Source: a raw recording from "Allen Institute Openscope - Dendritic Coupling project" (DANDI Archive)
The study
Awake, head-fixed mice, free to run on a wheel, watch Gabor-patch sequences and natural movies whose patterns are violated in later sessions. Two depths of a visual cortical area are imaged together to ask whether coupling between apical dendrites and cell bodies depends on how well visual input matches predictions.

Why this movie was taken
It is one of many recordings, not chosen for its content, from a session without violations. Male mouse 656228 (Cux2-CreERT2;Camk2a-tTA;Ai93, 95 days old), posteromedial visual area; layer 2/3 pyramidal neurons express GCaMP6f (brighter when calcium rises). Left: nominal 50 µm, aimed at apical dendrites (may include upper somata). Right: nominal 150 µm, aimed at cell bodies. Bright cells can ghost at the same spot in the other panel. Blank screen 0 to 9.8 s, then regular 'fixed' Gabor sequences to 50.1 s (four 0.3 s images, 0.3 s blank, every 1.5 s). Mean running speed is 2 to 5 cm/s at 2.5-7.5, 10-15 and 32.5-35 s, 2 to 6 cm/s at 42.5-50 s, otherwise about 0. Two-photon, 9.5 Hz, three raw frames averaged (about 0.3 s per frame), motion-corrected and denoised by the authors. Fixed contrast set separately per panel; orientation may be rotated or mirrored; scale not recorded.

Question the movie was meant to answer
Does calcium signal change at either depth during blank screen, Gabor sequences or running, and where, when and how do the two planes compare?

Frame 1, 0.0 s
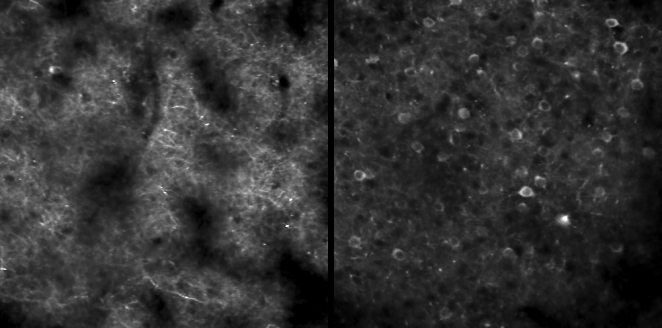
Layer 2/3 pyramidal neurons in the posteromedial visual area are being sampled at two levels of the same tissue. Their cell bodies integrate input and fire, while their apical tufts, near the surface, are known from other work to receive much long-range feedback. Spikes open voltage-gated calcium channels, and GCaMP6f reports the calcium that enters. Dendrites can also gain calcium through local synaptic input and regenerative events, or from spikes travelling back from the soma. The experiment asks how tightly the two compartments are coupled, and here how each behaves during a blank screen, predictable Gabor sequences and running.

The mouse is now viewing the blank screen and barely moving. The shallow plane is a dense mesh of fine processes with short bright dendrite-like segments, interrupted by dark gaps that are probably blood vessels and their shadows; one ring-like profile may be an upper soma. In the deep plane, scattered somata appear as rings because the indicator is largely excluded from the nucleus. A few are much brighter, and one is filled throughout, which could mean high calcium or heavy, nuclear-filling expression. One frame cannot separate activity from expression, so this is the baseline for later changes.

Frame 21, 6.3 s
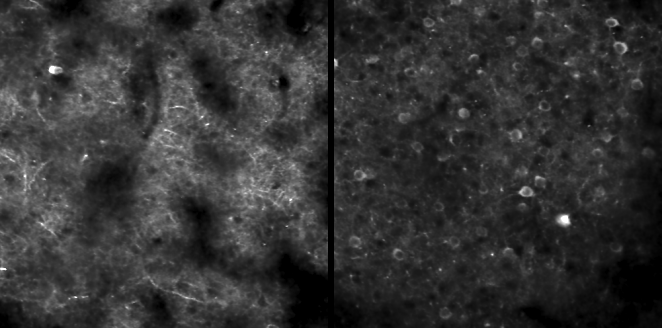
Two separate groups of neurons become active under the blank screen, one at rest and one during slow running, and each lights processes at both depths. At 1.3 to 1.9 s, before running, the brightest filled deep neuron flares and thin dendrites around it emerge. A shallow branch beside the central vessel gap rises and falls with them, peaking at 1.6 s. It is not at a matching spot, so a ghost is unlikely. One burst invading basal and apical dendrites would explain this, though no trunk is visible. This cell's brightness therefore includes activity as well as any heavy expression.

At 4.1 s, with running begun, a deep round soma and another at the field edge light up. Thin shallow branches and a fork at the tissue edge follow, brightest at 4.4 to 4.7 s, as the round soma already fades. Several light along their length, as expected if back-propagating spikes or dendritic regenerative events open calcium channels throughout a branch. Deep puncta and other short neurites take their turn around 5.0 to 5.4 s.

A compact shallow profile beside a dark gap, probably an upper soma, rises from 5.0 s and stays high to 6.3 s, consistent with a burst of spikes. The neuropil in both planes rises by only a few percent near 5 s, and most somata barely change, so a link to running is uncertain.

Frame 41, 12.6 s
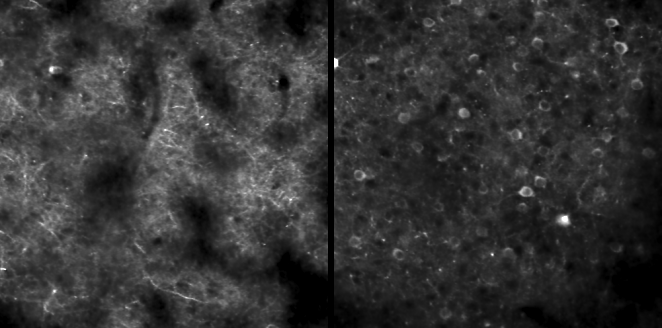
A group of apical dendrites and a deeper process now show matching calcium transients, a strong candidate for coupling between the planes. Still under the blank screen, several branch segments around the central vessel gap light up with a deep crescent, perhaps a soma edge or trunk. All are brightest at 6.9 to 7.3 s, sink by 7.9 s, flare again more weakly at 8.5 s and are near baseline by 9.5 s. The crescent is not at matching spots, so ghosting is unlikely. One neuron firing two bursts that invade its tuft would explain this, but no continuous path is visible and the order is unresolved.

Two thin shallow branches at one side of the tissue peak just before, at 6.6 to 6.9 s, while the deep edge soma is only fading, so they can be active without it. A deep soma flares alone around 9.1 s.

The edge-soma group then fires twice. The round soma and edge soma brighten by 9.5 s, before the Gabors begin, and the same shallow branches follow at 9.8 to 10.1 s and the fork at 10.1 to 10.4 s. Both somata and the branches rise again at 11.7 to 12.0 s, without the fork. Repeated co-activity makes a link more plausible.

The upper soma's transient decays. The neuropil shows no rise at Gabor onset and most somata stay steady.

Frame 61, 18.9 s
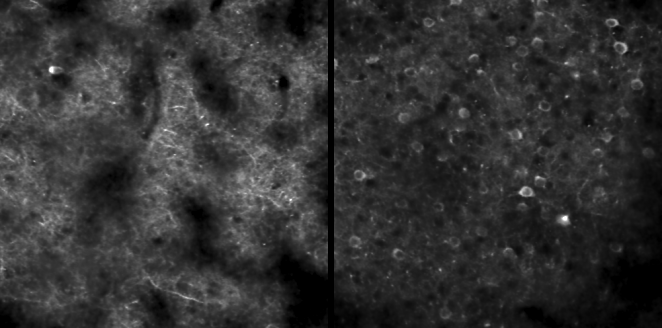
Brief firing continues, mostly in one plane at a time. The brightest filled deep neuron surges at 13.6 s and is close to its earlier level by 14.8 s, as expected from a short spike burst followed by calcium clearance. Its dendrites brighten faintly, and so does the shallow branch beside the central vessel gap that flared with it at 1.6 s, a weak second pairing. A spot at the soma's matching position in the shallow plane appears at the same time and is probably its ghost.

A straight shallow branch lights along its length from 14.2 s, peaks by 14.8 s and is dim by 15.8 s, with no obvious deep partner. This could be a local dendritic event, or a back-propagating burst from a soma outside the imaged plane. A deep soma flares at 15.1 to 15.4 s, in turn with no clear shallow partner.

The upper soma climbs during running, peaks near 14.2 s, stays high for about two seconds after running stops, then tapers from about 17 s and is mostly recovered by 18.9 s. That course suggests repeated firing not tied closely to movement. The deep edge soma and round soma decay.

The neuropil of both planes rises a few percent near 13.6 s, at the faster running, and subsides by 15.5 s. Repeated Gabor sequences bring no common rise in the somata.

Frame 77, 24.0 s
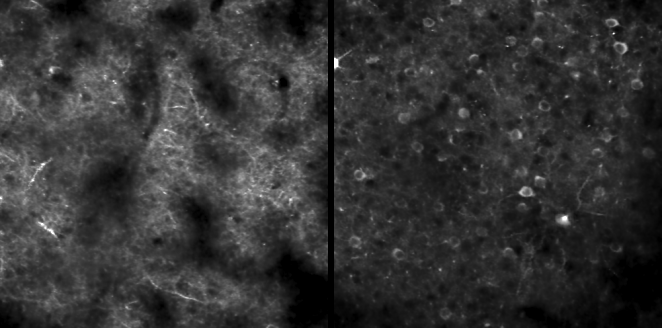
Calcium now surges in both planes within the same second, while the mouse is still and the Gabor sequences continue. Between 23.6 and 24.0 s the deep edge soma lights up with its process, probably a spike burst spreading into a dendrite, and two shallow branches brighten along their length. The same soma and branches fired together at 4.4, 9.8 and 12.0 s while running or close to it, so this association recurs across behavioral states. This time the round soma and the fork stay quiet, so neither is needed. The lower branch had flared briefly at 22.4 s, when the edge soma was quiet, so it can also be active without that cell. Coupling is more plausible but unproven, and no path joins them. A shallow edge spot at the soma's matching position is probably its ghost.

The brightest filled deep neuron hardly changes, but fine processes around and below it stand out faintly. Some were visible from 21.4 s, and their parent cells are uncertain.

The upper soma stays near its low level, with a slight rise around 20 s that is gone by 21.7 s, so its earlier bout of firing is over.

Most somata and the neuropil remain steady, so repeated Gabors still evoke no population-wide rise here.

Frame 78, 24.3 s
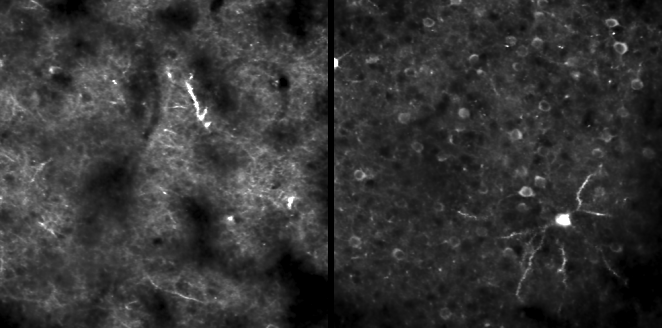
The brightest filled deep neuron fires what is probably a strong spike burst, and calcium rises through its dendritic tree within one 0.3 s step. Its soma saturates, and branches on several sides brighten along their length. Most converge on this soma, so the faint processes of uncertain parentage at 24.0 s are probably mainly its basal dendrites. Back-propagating spikes could open calcium channels throughout the tree this fast.

In the same step, the shallow branch beside the central vessel gap flares from a faint trace, with small segments nearby and farther off. These have no bright deep structures at matching spots, so they are unlikely to be ghosts; the spot over the soma probably is one. The branch also rose with this cell at 1.6 s and faintly at 13.6 s, so this is a much larger repeat of the same pairing and the strongest coupling candidate so far. The small far segment joins only now, perhaps because a stronger burst reaches farther. No connecting trunk is seen, and the order is unresolved.

The two earlier shallow branches already fade while the edge soma stays bright. Other somata barely change and the mouse is still, so this is sparse firing, not a population response to Gabors or running.

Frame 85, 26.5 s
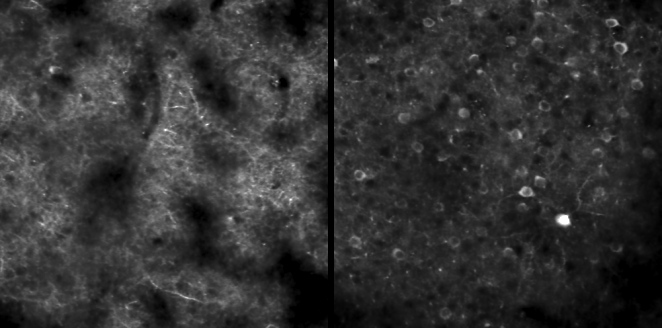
The bright deep neuron's burst ends and calcium is cleared, faster from its dendrites than from its soma. Its basal branches peak at 24.6 s, then fall to about a third within 0.3 s and are only faint traces by 25.2 s. The soma stays saturated. Its probable ghost in the shallow plane, which is less clipped, takes roughly 0.9 s to halve and is nearly gone by 26.5 s, so the slower somatic decline is probably not just an effect of saturation. Thin dendrites have more membrane per volume, so pumps probably clear calcium sooner there, although some continued somatic firing could also contribute.

The shallow branch beside the vessel gap, and a distant small segment, share the basal dendrites' course: peak at 24.6 s, weaker at 24.9 s, near their traces by 25.2 s. With the earlier pairings at 1.6 and 13.6 s, this strengthens the case that the branch belongs to the same neuron, invaded by each burst, though no trunk is visible.

The edge soma fades by 25.8 s. Other somata and the neuropil stay steady as Gabors continue in the still mouse.

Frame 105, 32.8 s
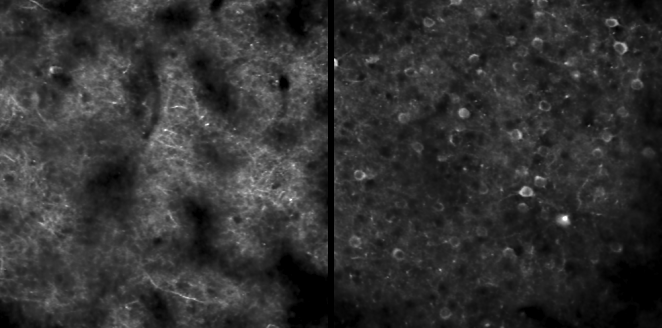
A shallow dendrite undergoes a large calcium event just after a modest rise in a deep soma. The deep edge soma brightens to about half its largest signal at 29.9 s, with a weak glow in its usual pair of shallow branches. One step later the forked segment at the tissue edge, only a faint trace until then, saturates; it stays bright from 30.3 to 30.9 s and is back near its trace by 31.5 s. Calcium fills the whole visible fork, as expected from a dendritic calcium spike or a burst invading from a soma outside the plane. The fork also followed the edge soma at 4.4 and 10.1 s, so that cell is a possible partner. But the fork stayed dark at 12.0 and 24.0 s, when the edge soma fired more strongly, so it may belong to another neuron or need a dendritic event of its own. No deep cell lies at a matching bright spot, so a ghost is unlikely. The mouse is still, and one event cannot be tied to a Gabor.

The upper soma rises from 27.4 s, peaks near 28.1 s and is back down by 29 s, suggesting a short bout of firing.

The bright deep neuron finishes most of its recovery by 28.7 s. The deep edge soma and round soma brighten modestly at 32.8 s, just as running resumes; most other somata and the neuropil stay steady.

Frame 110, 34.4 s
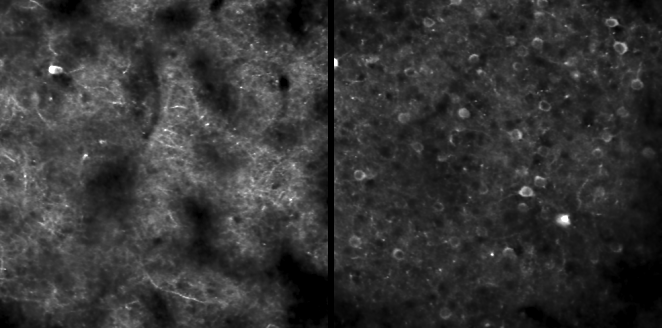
Sparse neurons fire in two waves as slow running resumes. At 33.1 s the deep edge soma surges with its process, the deep round soma brightens, and two shallow branches light along their lengths, with small segments farther off. The branches stay bright at 33.4 s and fade sharply by 33.7 s, as does the edge soma's process. The same edge soma and branches fired together at 4.4, 9.8, 12.0 and 24.0 s, so a link is more plausible, but the round soma is active too, except at 24.0 s, and no trunk is visible. The edge spot in the shallow plane is probably a ghost.

The second wave starts as the first wanes. Other shallow segments and deep puncta brighten from 33.7 s, and several of the same ones followed the edge soma's firing near 5 and 12 s, so the order of the two waves recurs. The upper soma climbs from 33.7 s and is bright by 34.4 s, as expected from continued spiking. A thin process above it emerges by 34.0 s, probably its own dendrite. The bright deep neuron rises only modestly.

The neuropil in both planes climbs by several percent from 32.8 to 34.4 s, a broad and weak rise that may accompany running, while most individual somata change little beyond it.

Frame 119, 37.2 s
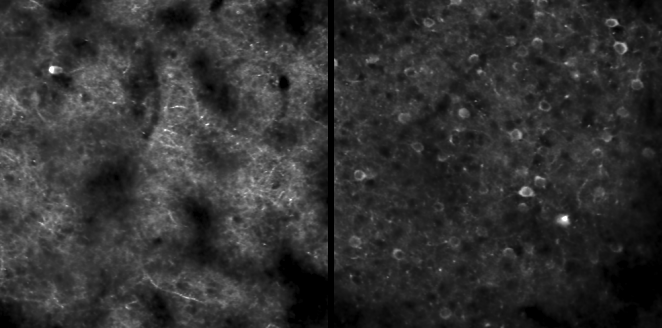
The neurons of the second wave wind down around and after the end of running, again with dendritic calcium falling before somatic calcium. The thin process above the upper soma is bright through 35.0 s, weaker at 35.3 s, low by 35.9 s and a faint trace by 36.3 s. The soma is still near its peak at 35.3 s, falls to about half between 35.9 and 36.3 s, and has lost most of its rise by 37.2 s, though it remains visibly bright. This repeats the dendrite-first decline of the bright deep neuron after 24.6 s and supports the process being the soma's own dendrite. Faster clearance in thin dendrites would explain it, though saturation may hide some earlier somatic decline.

The bright deep neuron also subsides gradually, and the deep cell at the field edge fades toward baseline. Shallow segments still lit at 34.4 s dim by 35.3 s.

At 35.3 s, another short dendritic stretch beside a small vessel, with scattered puncta, lights up and fades over the next second, with no evident deep partner.

The neuropil peaks in both planes near 35 s, as running ends, and sinks by roughly a tenth of its level by 37.2 s. Stopping is therefore followed by a weak, widespread decline, although single somata mostly stay steady.

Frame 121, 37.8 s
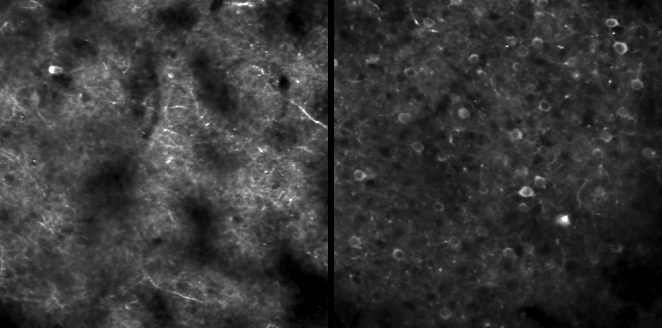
Thin dendrites in both planes gain calcium together in the still mouse, without an obvious surge in any imaged soma. In the shallow plane, a branch at the tissue edge goes from a faint trace at 37.2 s to clearly lit at 37.5 s and brightest at 37.8 s. A curved segment beside the small vessel, a stretch at another edge and scattered puncta rise on a similar course. The climb over two steps suggests sustained calcium entry, probably from several spikes or a longer dendritic event.

In the deep plane, short processes near one border emerge faintly at 37.5 s and stand out at 37.8 s. Bright shallow branches do not lie at matching spots, so these are unlikely to be ghosts. A burst in a neuron whose soma lies outside both planes could light apical and deeper dendrites together, but several cells firing at once would look similar. The upper soma and bright deep neuron hardly change, making them unlikely sources.

The neuropil brightens at the same moment, by about a tenth of its level in both planes and across nearly the whole field. It does so at rest, so its broad fluctuations do not need running. Most somata show nothing beyond this shared rise as Gabors continue.

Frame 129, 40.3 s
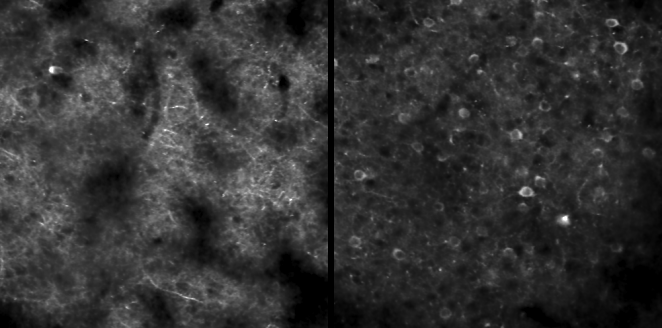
A deep-plane neuron, quiet until now, fires what is probably a brief spike burst, just as the dendrites lit at 37.8 s clear their calcium. It saturates at 38.1 s, is dimmer but still raised at 38.8 s, and is near baseline by 39.4 s. The shallow edge branch is already weaker at 38.1 s and only a trace by 38.8 s, and the deep border processes fade with it. This shared decline fits a common source for those dendrites, but the soma was near baseline when they peaked, so it is an unlikely driver.

A different shallow branch, at the opposite edge, then lights at 39.1 s, peaks near 39.4 s and is fading by 40.0 s. A deep punctum at the matching spot may be its ghost; a fainter deep process farther off, visible by 40.3 s, is not at a matching spot. Beaded neurites beside the small vessel brighten by 39.1 s and persist, probably part of another cell.

The upper soma slowly subsides. Most other somata stay steady in the still mouse, so Gabors again bring no shared rise.

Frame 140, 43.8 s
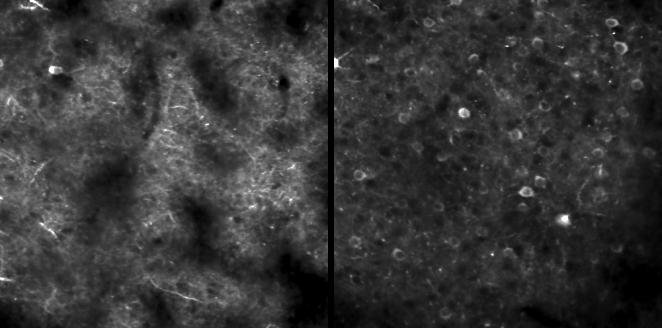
A shallow dendrite shows repeated calcium transients, then a deep soma and several shallow branches become active together as running resumes. The branch at the tissue edge, the one that peaked near 39.4 s, lights again at 41.0 and 42.6 s, dimming between and afterward. A small segment nearer the upper soma follows both events, so they may share a parent cell; the deep punctum at the branch's matching spot is probably its ghost. The spacing resembles the 1.5 s Gabor cycle, so locking to one image is possible, but so few events cannot show it.

Between 43.5 and 43.8 s the deep edge soma saturates and its processes light up, the round soma brightens, and several shallow branches and the edge fork light along their lengths. This is the same edge-soma and branch association seen at 4.4, 9.8, 12.0, 24.0 and 33.1 s, which makes recurrent co-activity clear. The round soma joined each time except at 24.0 s, when the mouse was at rest. Both somata remain possible sources and no trunk is visible. Running may contribute, but the edge soma also fired at rest.

The neuropil of both planes begins to rise at 43.8 s, while most somata stay steady.

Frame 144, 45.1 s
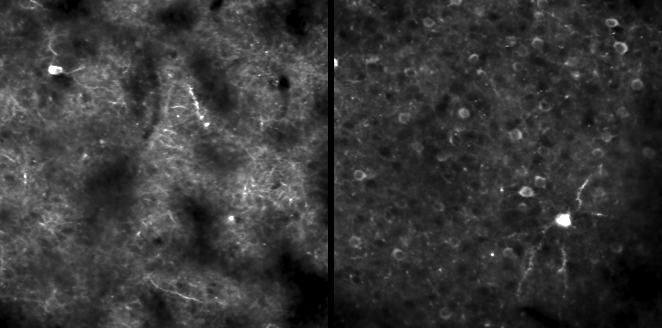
The bright deep neuron fires what is probably another strong burst, and the shallow branch beside the central vessel gap lights up with it again. The deep neuron's basal branches and that shallow branch rise slightly at 44.8 s; by 45.1 s the soma saturates, its dendrites shine on several sides, and the shallow branch is bright along its length. The dendrites reach less than half their 24.6 s brightness, and the small far segment seen then stays dark, as expected of a weaker burst. The compact shallow spot at the soma's matching position is probably its ghost, but the branch is not at a matching spot. The pairing was also present at 1.6 s and faintly at 13.6 s, so one neuron whose bursts invade both basal and apical dendrites is now likely, though no trunk is visible. Both dendritic sets rise in the same step, so the order remains unresolved. Pairings have come at rest and during running, so running is not required.

The edge-soma group has meanwhile wound down: its shallow branches and the round soma drop by 44.4 s. The upper soma climbs and its thin processes stand out, consistent with renewed firing.

The neuropil of both planes keeps rising across the whole field as running speeds up, while few individual somata stand out above it.

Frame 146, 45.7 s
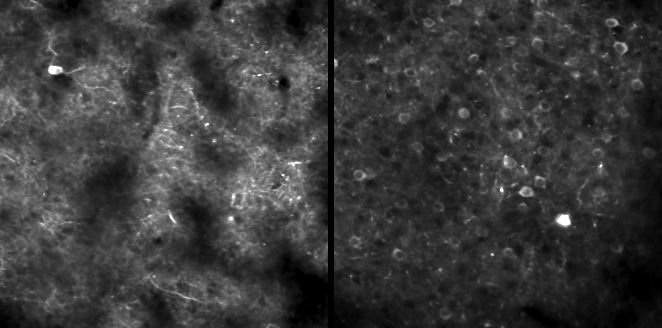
The bright deep neuron's burst appears to end, and its basal dendrites and the paired shallow branch clear calcium together. Both sets are weaker at 45.4 s and only faint by 45.7 s, while the soma remains saturated; its probable ghost in the shallow plane is dimmer by 45.7 s. Having shared both rise and decline in every burst so far, the basal dendrites and that branch more probably belong to one neuron, though a shared input to two cells could still mimic this. The faster dendritic fall again fits quicker clearance in thin processes, since the ghost, less clipped than the soma, also outlasts the dendrites.

As this cell winds down, a different group becomes active. By 45.7 s a previously faint deep soma and short neurites around it brighten, while shallow segments and puncta light up at the far side of the tissue. Another short shallow branch had already begun to rise at 45.4 s. None lies at a matching bright spot, so ghosting is unlikely, but their parentage is unknown.

The deep edge soma keeps fading and the upper soma stays bright. The neuropil, by contrast, nears its highest level of the recording in both planes, about a tenth above its usual, at the fastest running. Such broad signal pools many fine processes, so it can rise while most somata show no transient of their own.

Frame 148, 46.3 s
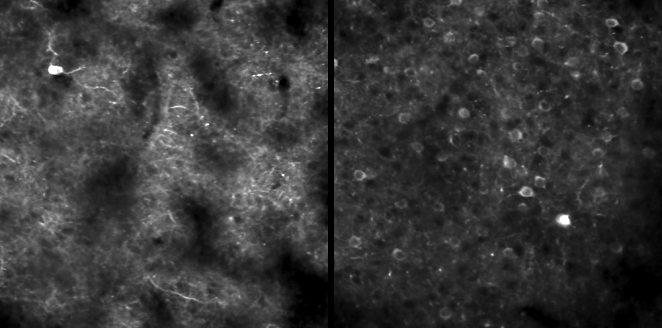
The group that had just become active falls quiet within about 0.6 s, so its firing was probably one short burst. The newly active deep soma brightens further to 46.0 s and drops by 46.3 s, while the short neurites around it are already weaker at 46.0 s and nearly lost by 46.3 s. The shallow segment and puncta at the far side of the tissue fade on a similar course. That shared decline makes one parent cell or common input possible, but this is a single event with no visible trunk. The other short shallow branch falls steadily from 45.7 s.

The upper soma, by contrast, stays saturated, and a thin process leading away from its side becomes clearer over a longer stretch by 46.3 s. Because thin dendrites have cleared calcium quickly here, its brightening suggests fresh spiking rather than lingering calcium, if it belongs to that soma.

The bright deep neuron begins to recede, as does its probable shallow ghost. The neuropil stays near its highest level in both planes while the mouse runs fastest, but most individual somata show no transient of their own as Gabors continue.

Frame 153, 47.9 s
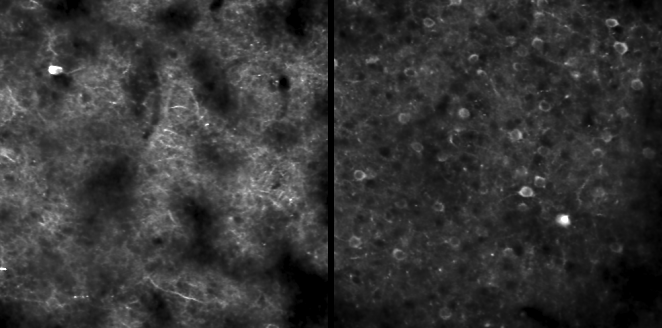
The upper soma's burst winds down, and calcium again leaves its thin processes before its cell body. The side process, the longer stretch beyond it and the branch above are still clear at 46.7 s, weaken from 47.0 s and are faint by 47.9 s, while the soma remains near saturation and recedes only slightly. This repeats its decline after 35.3 s, strengthening the case that these are its dendrites; saturation may still hide an earlier somatic fall.

Other shallow dendrites take brief, separate turns. Segments across the tissue brighten around 47.0 to 47.3 s and then weaken; a branch at the opposite edge peaks near 47.3 to 47.6 s and fades by 47.9 s, as an edge spot and a short row of puncta appear. None has an evident deep partner, so local events or bursts from somata outside the planes are possible.

The briefly active deep soma reaches near baseline by 47.0 s, and the bright deep neuron subsides slowly. The neuropil falls back by about a tenth in both planes between 46.7 and 47.9 s, around the time running slows, which fits a broad, weak link to running. Most somata stay steady.

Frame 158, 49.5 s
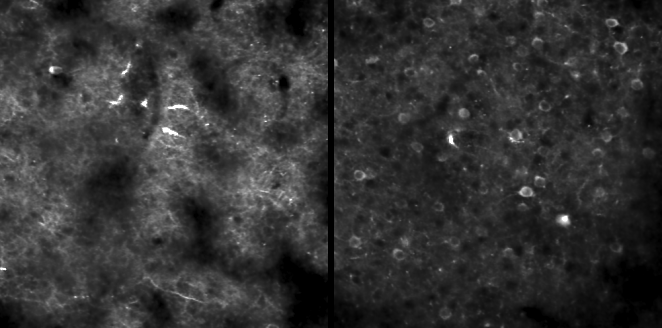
The deep crescent and the apical branches around the central vessel gap fire together again, about as strongly in the crescent as at 6.9 s and as strongly or more weakly in the branches. Both are near baseline at 48.9 s, then by 49.2 s the crescent shines and five shallow segments light up, brightening further at 49.5 s. With the paired peaks at 6.9 and 8.5 s, this third coincidence makes one neuron, with bursts invading its tuft, more likely, though a trunk and the order remain unresolved. The branches do not match the crescent's position, but a tiny shallow speck that does is probably its ghost; puncta beside another deep soma lie near one branch and could be ghosts. The strongest events, at 6.9 and 49.5 s, fell during running, too few to show a link, and the first occurred without Gabors.

Earlier, a separate shallow segment and forked dendrites brighten at 48.2 s, peak at 48.5 s and fade by 49.2 s; a faint deep soma rises modestly with them. The upper soma, its processes already quiet, now clears much of its calcium. Most somata stay steady, and the neuropil sinks back to its low resting range.

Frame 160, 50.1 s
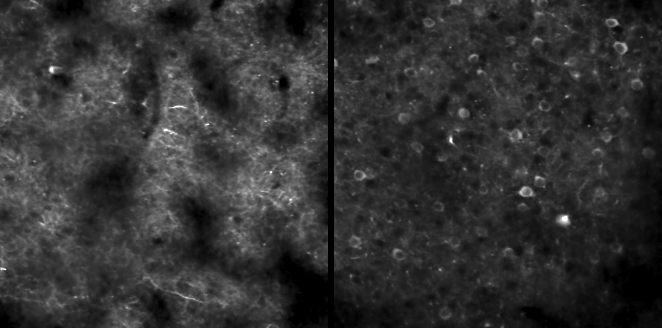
The burst shared by the deep crescent and the apical branches ends, and calcium is cleared from both planes, faster from the branches. All five shallow segments weaken by 49.8 s. By 50.1 s the three on one side of the vessel gap are faint traces, and the two on the other side, still visible, keep about a quarter of their rise. The crescent dims over the same steps but keeps nearly half. Shared rise and overlapping decline again favor one neuron, though shared input to separate cells remains possible. The crescent's slower fall fits a thicker compartment, either a trunk or a soma edge, so its identity stays open. The deep puncta beside another soma fade with the nearby shallow branch, as a ghost would.

The upper soma has returned to about its baseline, and the bright deep neuron is back near its lowest level, still bright mainly because of its strong resting signal.

The neuropil ends near its lowest level too. Across this recording, activity came as sparse bursts, some probably coupled across depths, over a weak neuropil signal shared by both planes that tended to be higher during running. Predictable Gabors brought no visible population-wide shift.

